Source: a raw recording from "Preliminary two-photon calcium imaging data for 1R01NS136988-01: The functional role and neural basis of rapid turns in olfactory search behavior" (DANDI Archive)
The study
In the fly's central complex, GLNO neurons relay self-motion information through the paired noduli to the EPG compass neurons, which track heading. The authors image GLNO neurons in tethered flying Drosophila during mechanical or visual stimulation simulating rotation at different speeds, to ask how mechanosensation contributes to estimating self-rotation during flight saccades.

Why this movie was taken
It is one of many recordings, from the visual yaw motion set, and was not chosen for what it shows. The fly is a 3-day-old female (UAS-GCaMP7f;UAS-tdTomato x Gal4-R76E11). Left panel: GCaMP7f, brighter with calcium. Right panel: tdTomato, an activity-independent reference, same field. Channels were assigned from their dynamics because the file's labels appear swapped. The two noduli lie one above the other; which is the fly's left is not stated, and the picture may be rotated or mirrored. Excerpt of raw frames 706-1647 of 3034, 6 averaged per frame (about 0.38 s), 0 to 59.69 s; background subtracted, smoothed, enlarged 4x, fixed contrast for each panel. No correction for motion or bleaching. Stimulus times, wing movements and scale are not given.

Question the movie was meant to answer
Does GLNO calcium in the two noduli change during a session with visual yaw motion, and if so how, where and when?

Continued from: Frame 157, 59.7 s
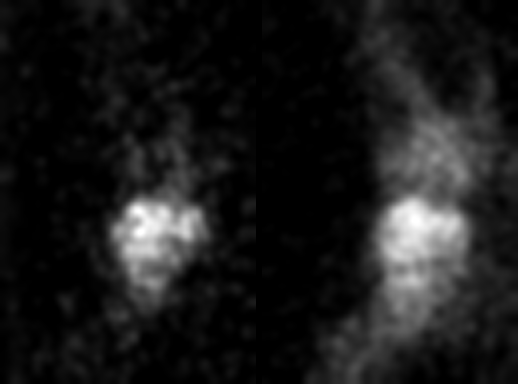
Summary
GLNO neurons carry self-motion signals to the paired noduli, where they contact P-EN neurons (PMC9477501). In walking flies, P-EN calcium flip-flops between the noduli as the fly turns (PMC5440168) and helps update the EPG heading signal, so an imbalance between GLNO terminals could encode turn direction and speed. Calcium here changed mostly in the nodular terminals, while the tdTomato arbors persisted throughout.

From moderate calcium on both sides at 0 s, activity swung back and forth. The lower nodulus led strongly, with the upper at a trace, about a dozen times (about 3, 11, 12–14.5, 23, 31–33, 44, 49, 50, 54 and 59.7 s among them). The upper led strongly, with the lower near its floor, about as often (about 0.8, 9.5, 18–21, 24–28, 29–30, 34.5, 36–38.6, 45.5, 52 and 56.2–58.2 s). Both sides were loaded together near 5–6 and 40–43 s and nearly silent together at 28.7 and 36.0 s. Opposing signals therefore probably ride on a variable shared drive. Upper leads looked like resting tone at first, but their size and duration make them active responses.

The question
Partly answered. GLNO calcium clearly changes in both noduli, mostly in opposite directions (correlation about −0.5) and sometimes together. The 11.1 and 59.7 s frames show calcium concentrated in the lower nodulus, 45.2 s shows the reverse, and 40.2 s shows both active. Swings recur throughout the minute, from steps within about 0.4 s to plateaus of two to three seconds. Each nodulus's tdTomato rises slightly with its own calcium, as bleed-through would produce, and the remaining changes are only a few percent apart from a slow decline, so movement or bleed-through may exaggerate some swings but cannot explain them.

The movie does not show that visual yaw causes them, nor which direction or speed each represents. Other flies in this dataset show similar alternation, including one in a mechanosensory session, so the pattern alone does not point to vision. Stimulus times, wing records and the noduli's left-right identity are needed.

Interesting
1. Excitation and suppression sometimes separate. Lower calcium fell before the upper recovered near 4.2, 15 and 55 s, upper loss preceded the lower surge near 22 s, yet the swap at 24.1 s was abrupt, and no side led consistently overall. This could mean partly separate inputs to each side. Moderate confidence, since calcium clearance and GCaMP7f decay blur timing. Voltage imaging, or silencing candidate inhibitory inputs, could test it.

2. The two sides usually trade calcium, but the shared level was high near 5–8 and 40–43 s and very low at 36.0 s. It could reflect flight state or arousal, or gaps and overlaps between separate left and right signals. Confidence is high for the change, low for its cause. Motion-corrected calcium could be compared with wingbeat records during flight, rest and darkness.

3. The lower swings look stronger, but mainly because that arbor carries about 1.4 times the tdTomato. Relative to labelled arbor, peaks on the two sides are similar and strong upper leads took somewhat more of the minute than lower ones. Any turning or stimulus bias is therefore unproven. Moderate confidence, since expression of the two proteins may differ. Balanced left and right stimuli across flies, with per-side normalization, could settle it.

